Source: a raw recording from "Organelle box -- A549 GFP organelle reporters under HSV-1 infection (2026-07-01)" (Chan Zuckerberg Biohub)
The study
Live A549 human lung adenocarcinoma cells, each well carrying one GFP-tagged organelle marker, are left uninfected or given mCherry-tagged herpes simplex virus 1 (HSV-1) at MOI 3 and imaged on a spinning-disk confocal every 3 h.

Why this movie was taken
It is one of 16 fields from infected well B4; 9 uninfected fields come from well A4. The set records organelle markers with and without virus; nobody chose this field for what it shows. Four panels show one field. Top left: GFP-tagged ACTB (actin cytoskeleton), a maximum projection that may not span the cells' whole depth. Top right: label-free phase, one plane. Bottom left: the virus's mCherry, which fills infected cells, one plane. Bottom right: Hoechst (DNA), one plane. Seven frames, at 0, 3, 6, 9, 12, 15 and 18 h after virus was added; 0.351 µm per pixel. Fluorescence is reduced in size, at gamma 0.7 and fixed contrast, so the brightest parts can saturate. Bleaching, drift and focus are uncorrected. Cells can move, divide or detach unseen between frames. Fields of one well may overlap and are not independent replicates.

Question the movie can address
What, if anything, changes in the actin marker, cell shape, nuclei and viral mCherry signal over 18 h after virus is added?

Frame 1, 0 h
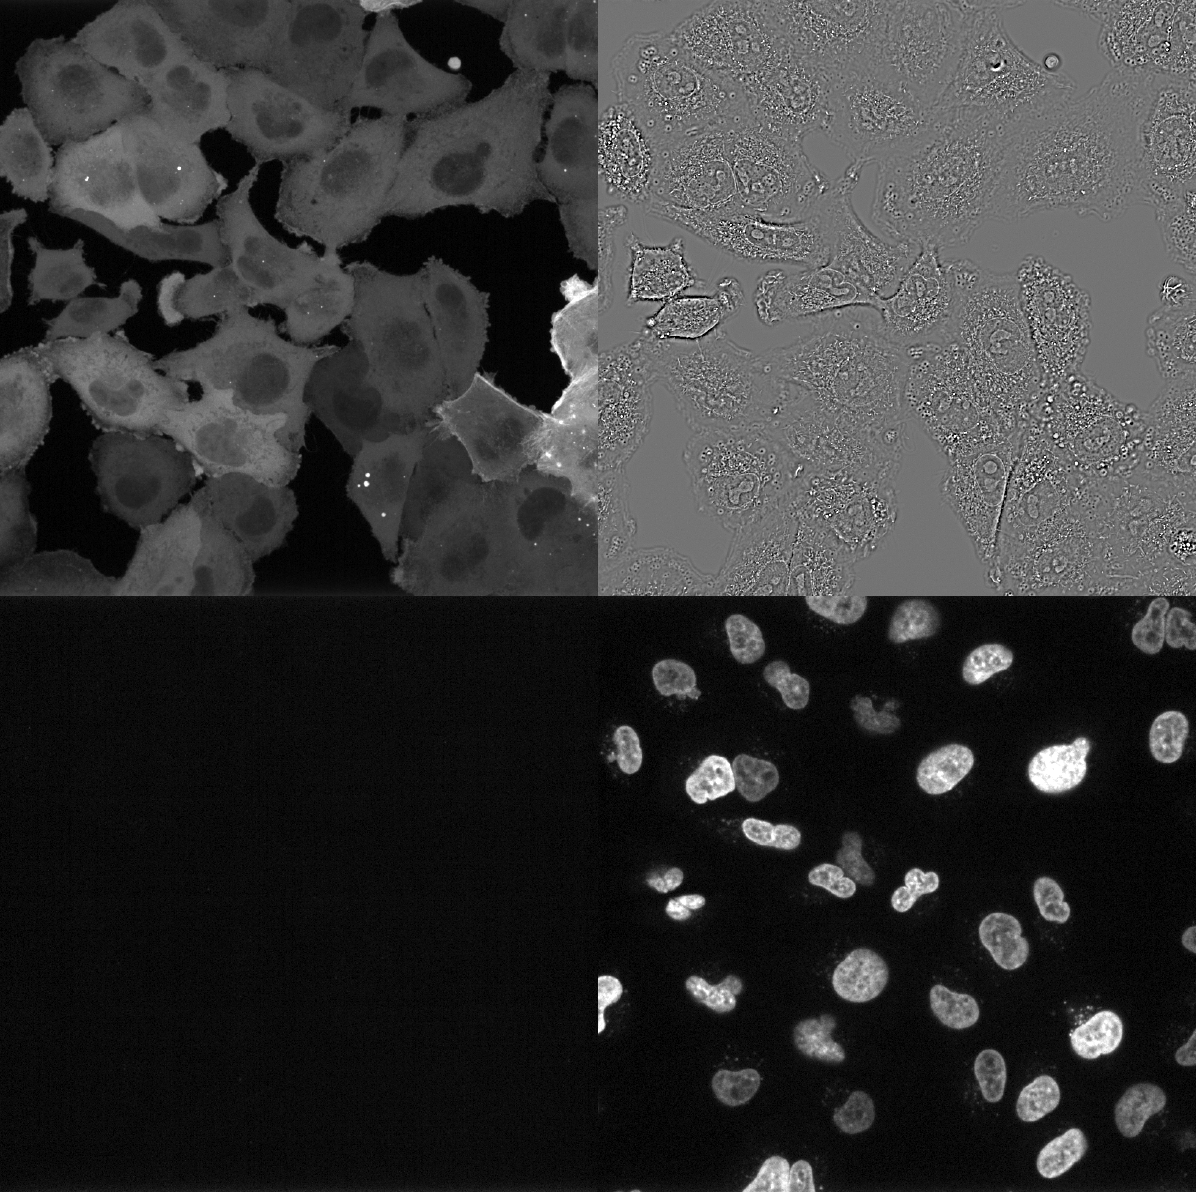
These A549 lung carcinoma cells form a flat, adherent epithelial sheet with gaps, and at 0 h they show no sign of viral gene expression: mCherry is at background everywhere. That is expected, because HSV-1 must first enter, travel to the nucleus and release its DNA before the reporter can be made. At MOI 3, random uptake predicts that about 95% of cells receive at least one infectious particle, though the timing should vary from cell to cell.

Actin normally cycles between monomers and filaments, which support spreading, edge protrusion and adhesion. Here ACTB-GFP is mostly diffuse in the cytoplasm and weaker over nuclei, probably reflecting a large unpolymerised pool, while fine spikes and ruffles at free edges mark filament-rich cortex. Its level differs greatly between cells, with an especially bright cluster at one margin, so each cell is best judged against its own starting level.

Most cells are well spread, with granular cytoplasm and visible nucleoli; a few are already compact. Many nuclei are lobed or constricted, and Hoechst puncta surround some of them. These features precede any detectable viral expression and so cannot later be credited to infection. The experiment now asks whether viral expression is followed by actin reorganisation, loss of spreading or altered chromatin.

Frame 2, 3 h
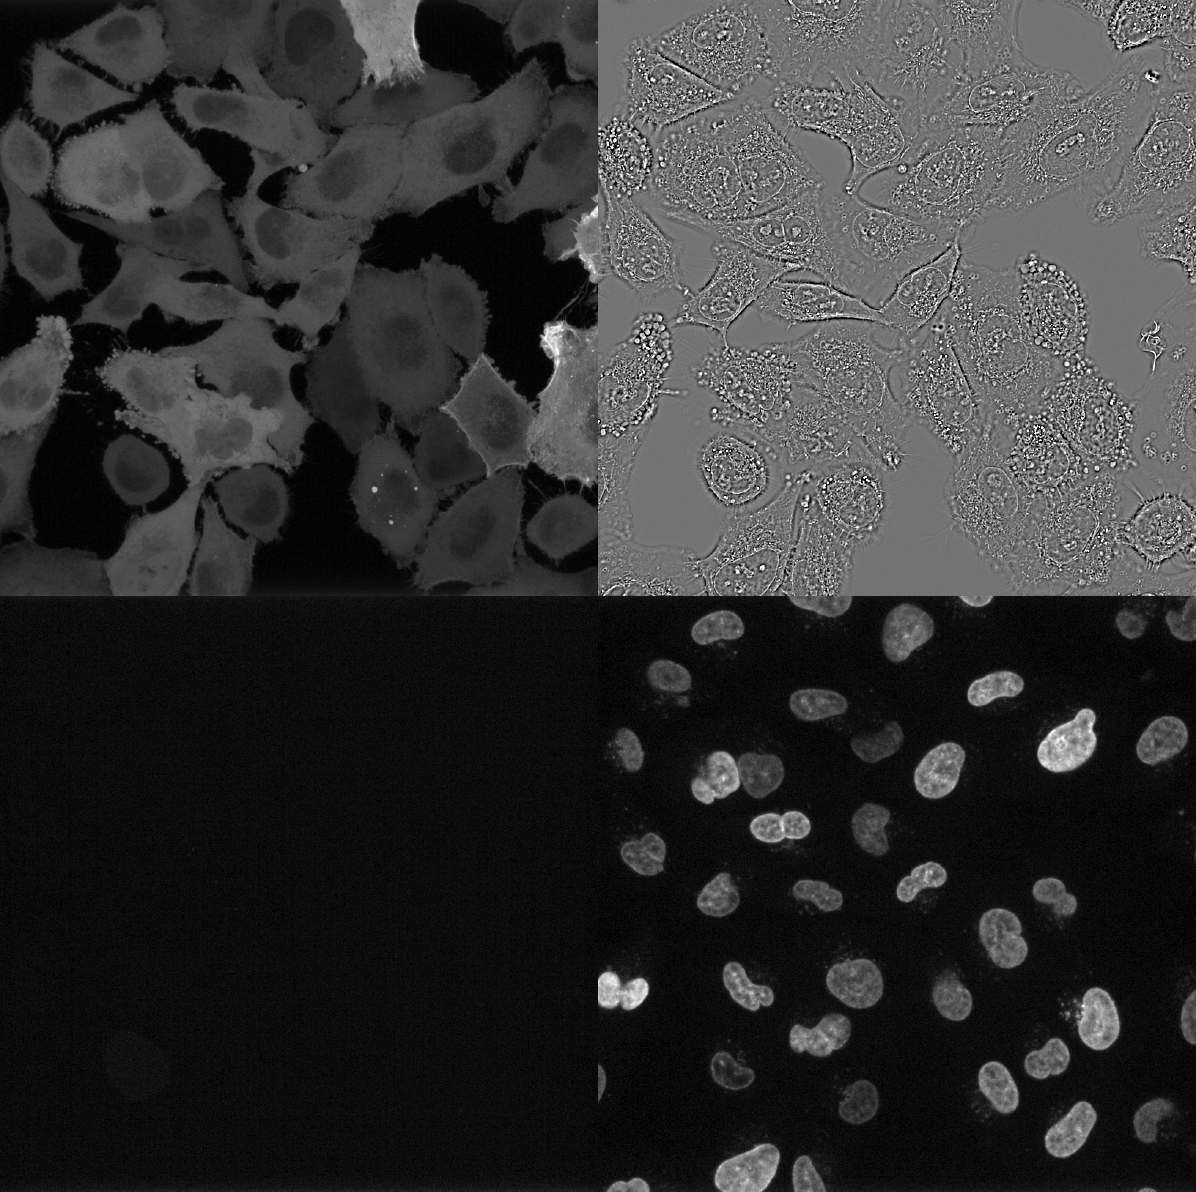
At least one cell has begun expressing the viral reporter: mCherry faintly fills a cell near the lower left, while every other cell remains at background. Entry, genome delivery, transcription and fluorophore maturation fit within 3 h, so this is probably the earliest of many infections; unlit cells may still carry virus.

This cell has also lost much of its spread area. It was broad and spiky-edged, and is now compact and smooth in ACTB-GFP and phase, as expected if adhesions release and the cortex contracts. Its Hoechst has become dimmer inside with a clearer rim, perhaps early chromatin displacement toward the envelope, though focus could contribute. Several mCherry-negative cells are withdrawing too: neighbours at the upper left have parted, with fine ACTB-GFP threads in the new gaps, and others have compacted. Uninfected fields spread further over the same 3 h, so this early pulling back already sets the infected well apart.

Two compact cells at the left have apparently flattened, their nuclei broadening, perhaps daughters respreading after division. Hoechst falls in most nuclei, by about a quarter across the field. Uninfected fields imaged the same way lose little, so bleaching alone does not explain it; altered dye uptake, focus or early chromatin change might.

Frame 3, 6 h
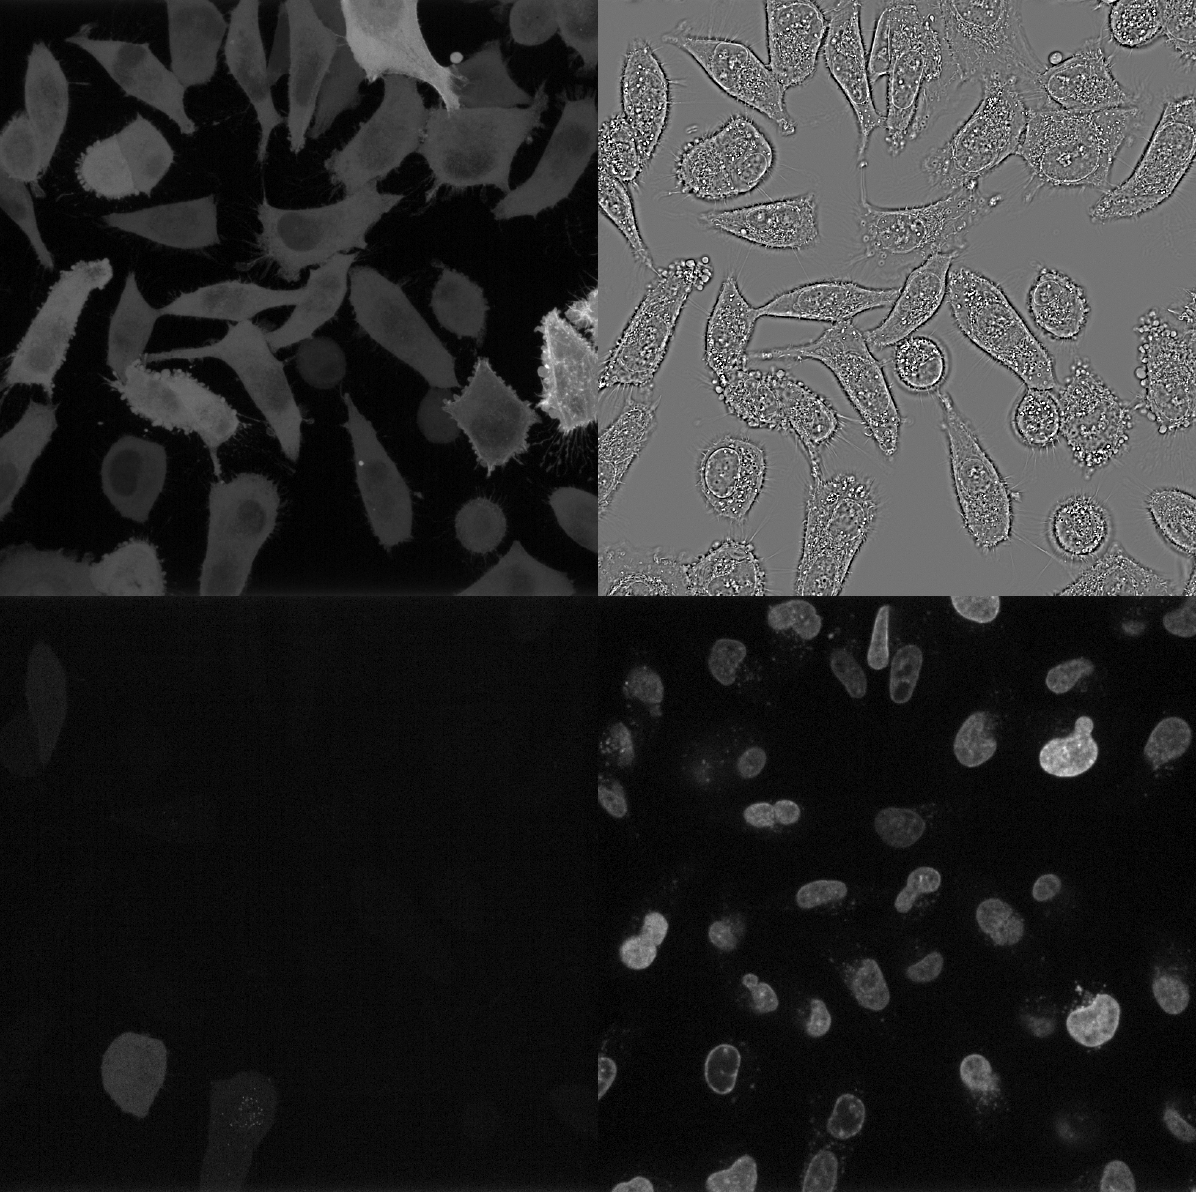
The epithelial sheet is coming apart. Broad cells have narrowed into spindles or rounded up, and the gaps have widened, with cell cover falling from about 75% to 51% of the field and fine ACTB-GFP spikes around many margins. Those trailing behind shrinking cells are probably retraction fibres, left where adhesions persist while actomyosin pulls the body inward. ACTB-GFP remains abundant, so in most cells actin seems to be rearranged rather than lost.

Most retracted cells still lack detectable mCherry. Three uninfected fields of another well instead kept spreading, to 80–89% cover at 6 h, so imaging or ordinary culture is an unlikely cause. The withdrawal goes with virus exposure, probably through infections not yet lit, although signals from infected neighbours remain possible.

The first reporter-positive cell has brightened clearly without rounding further, and Hoechst now outlines its nucleus as a rim around a dim interior. This strengthens the earlier suggestion of marginated chromatin, probably pushed aside by growing viral replication compartments. A nearby cell now expresses mCherry, with unexplained puncta near one nucleus; two at the upper left are faintly positive, and several others sit just above background. Dim, blurred nuclei in round cells may simply have risen out of focus.

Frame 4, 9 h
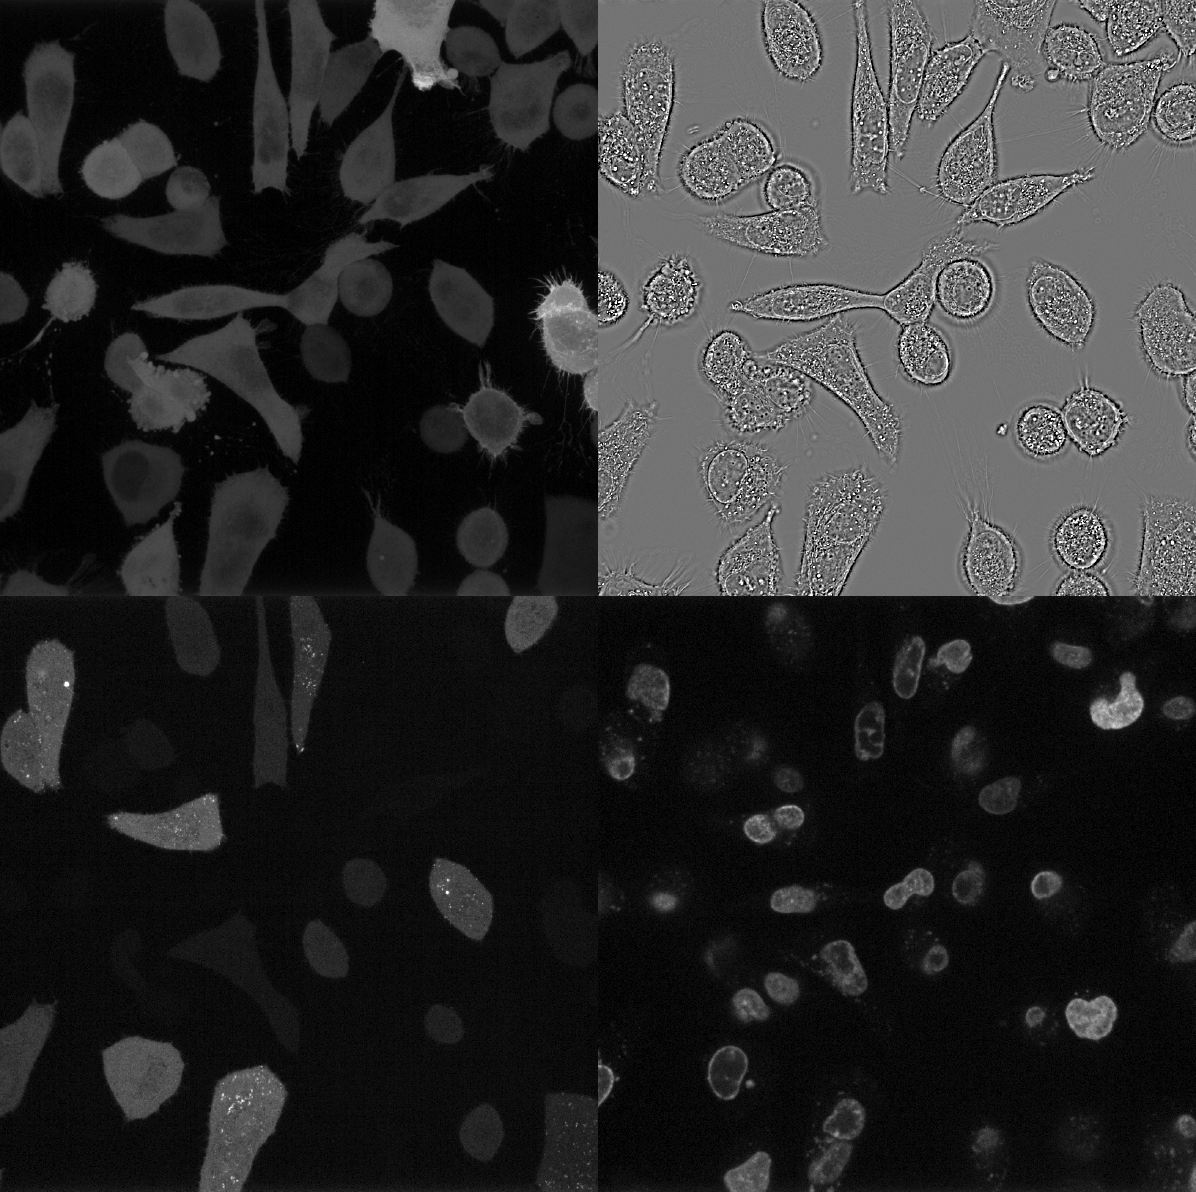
Viral gene expression has now spread from about four clear cells to well over a dozen, at very different mCherry levels, as expected if the cells were infected at much the same time but progressed at different speeds; in other HSV-1 infections started together, onset can differ by more than 3 h between cells (PMC5671993). Several cells that were round and dark at 6 h now show faint mCherry, so in these cells contraction came before detectable reporter. That supports the earlier idea that they were infected but unlit.

Rounding still does not track mCherry. The first positive cell has respread slightly while its reporter roughly doubled, and its neighbour has overtaken it and stays broad. By contrast, two mCherry-negative cells have contracted strongly, leaving ACTB-GFP-rich spikes and trailing fibres; one keeps a bright, filled nucleus. Delayed infection or signals from neighbours could explain them; culture stress is less likely, since uninfected fields keep spreading while cell cover here falls to about 40%.

Chromatin in several positive cells forms rims around dim interiors or voids, consistent with growing replication compartments. Bright mCherry puncta now appear in several cells, possibly aggregates or lysosomal reporter.

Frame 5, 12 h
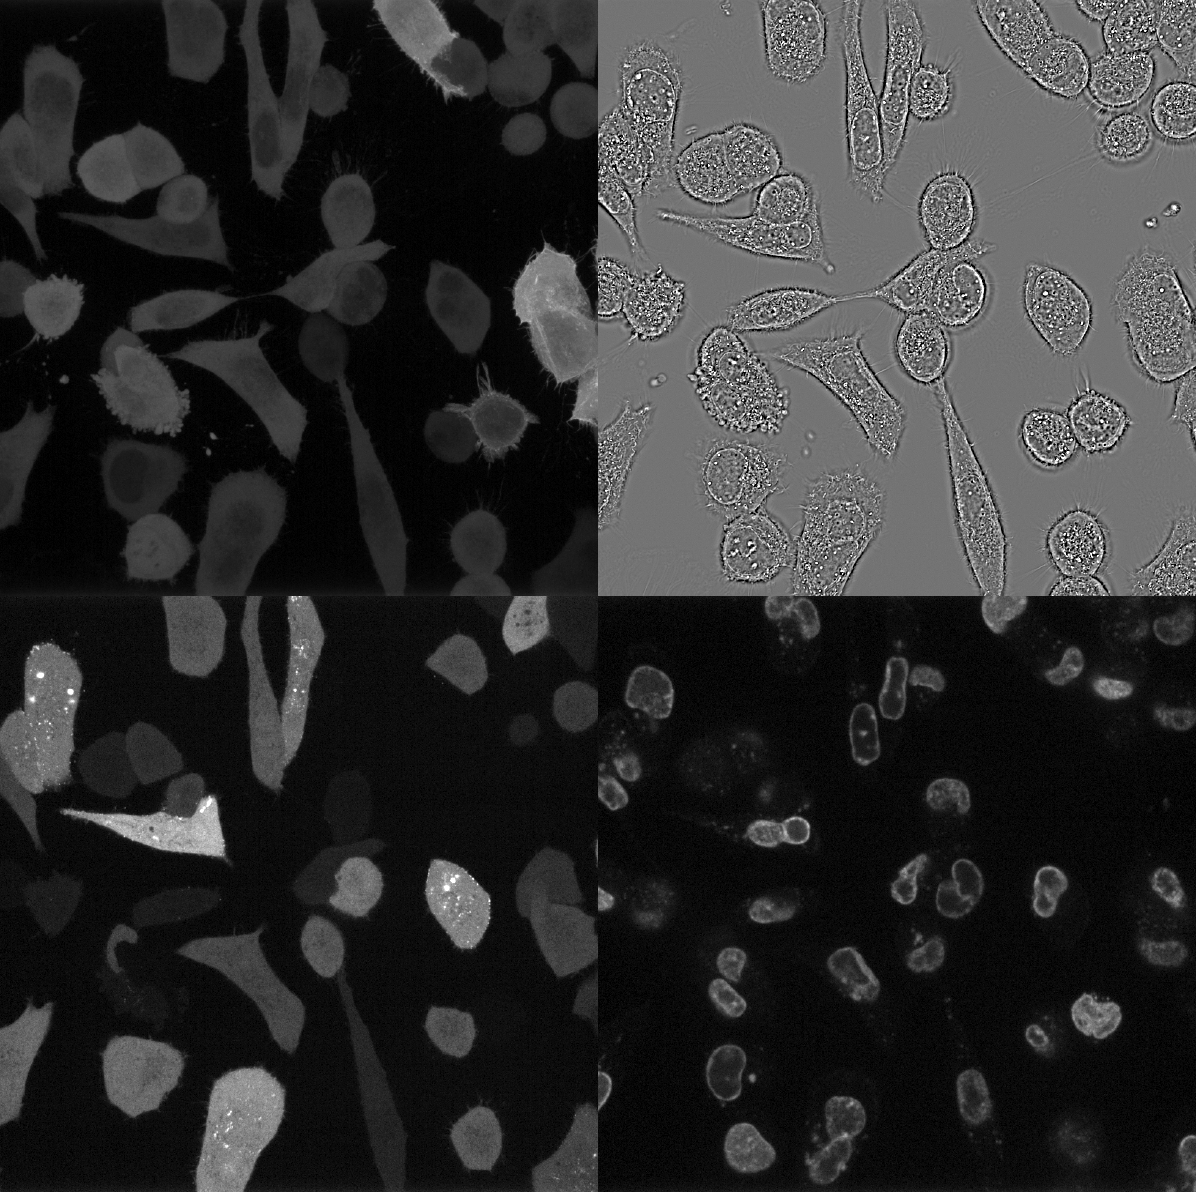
Viral expression has become nearly field-wide: cells that were dark or barely lit at 9 h now carry diffuse mCherry, and a round cell at the centre has jumped about tenfold. Most of these were probably slower infections from the original inoculum, though 12 h also allows spread from early producers. The first positive cell has gained another 40–50% after doubling in the previous interval, so its expression is still rising but more slowly.

Shape still follows its own course. The ACTB-GFP-bright pair at the margin has respread while turning mCherry-positive, whereas a tapered cell near the first positive one has rounded while still dark. Of the two contracted dark cells, one is now faintly positive, supporting delayed infection; the spiky one, with its bright, filled nucleus, is only just emerging above background.

More positive cells show a Hoechst rim around a dim interior, consistent with growing replication compartments. mCherry puncta have enlarged in several cells, which fits coalescing aggregates or lysosomal build-up. ACTB-GFP has dimmed in some strong producers but hardly changed in the spiky and tapered cells with little or no reporter. Bleaching should affect both, so infected cells may be losing tagged actin, though a change in thickness could contribute.

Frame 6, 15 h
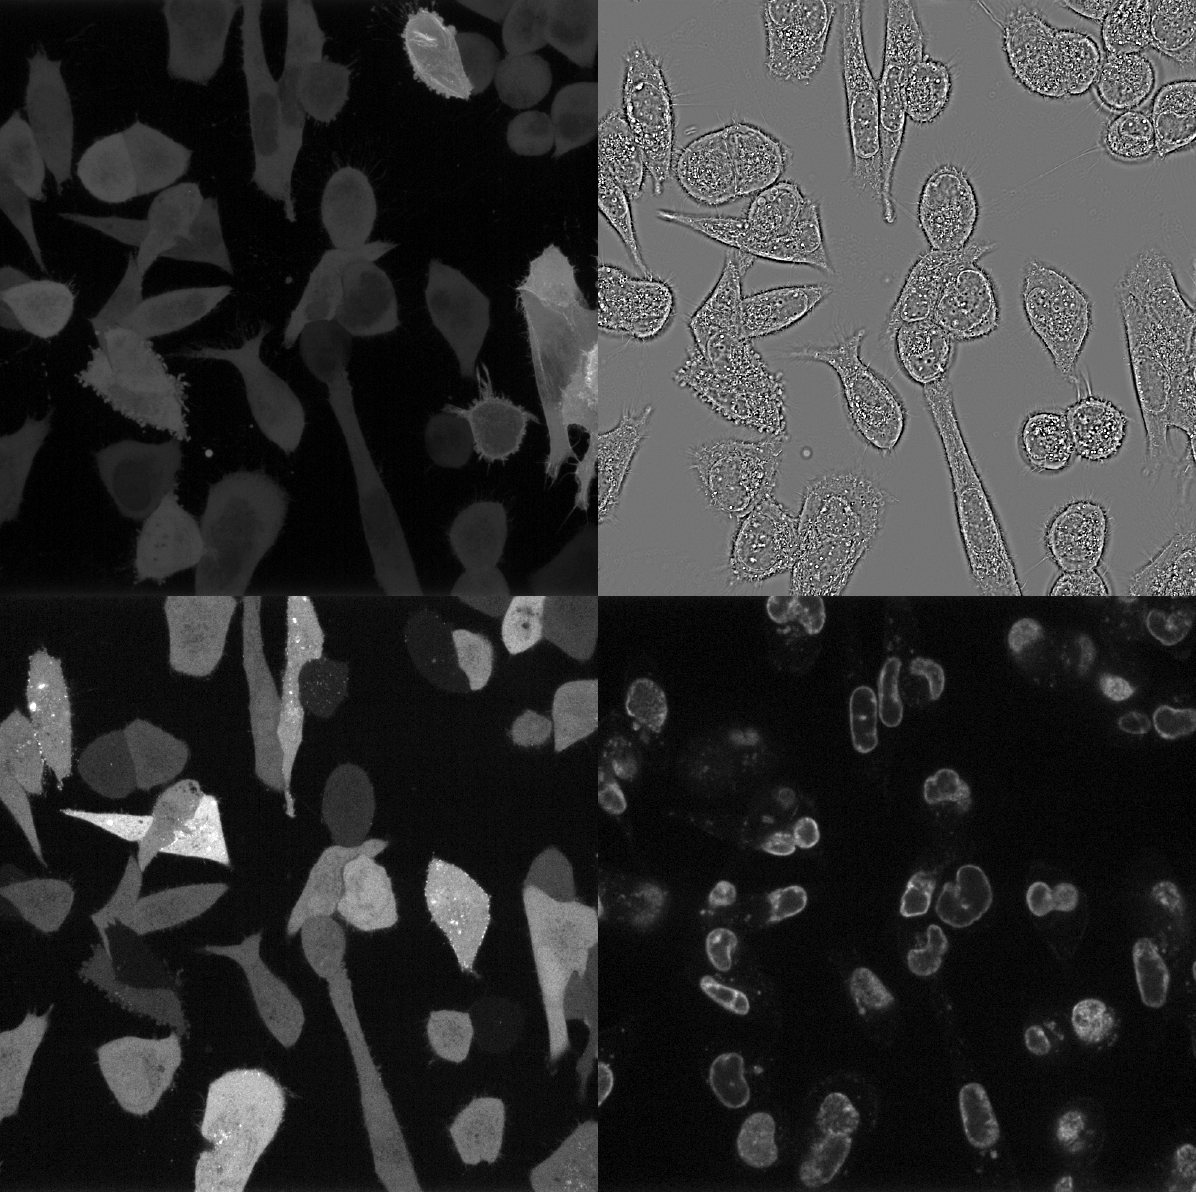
Infection is now filling in among the latecomers. Cells faint at 12 h, including the long spindle, the central polygonal cell and a left-hand spindle, have risen to moderate mCherry. The early producers have not stopped: their reporter climbs by about a quarter to a third, a smaller step than in earlier intervals, so expression is slowing rather than flat. The spiky, contracted cell has risen further but stays faint, supporting delayed infection, from either the inoculum or neighbours. Its bright, mottled nucleus fits an early stage, although one cell cannot prove this.

Late expression does not impose one shape. A round cell has spread into a tapered form across the brightest producer, and the ACTB-GFP-bright pair at the margin has elongated, showing linear actin bundles and spikes as one member's mCherry rises sharply. Meanwhile a broad positive cell has narrowed, leaving a tail. Infected cells therefore still remodel actin and adhesions.

Smooth Hoechst rims around dim interiors persist, and the central nucleus has grown in section from about 245 to 315 µm², as expanding replication compartments could produce. The diamond-shaped producer's nucleus is now strongly two-lobed, but lobed nuclei predated infection.

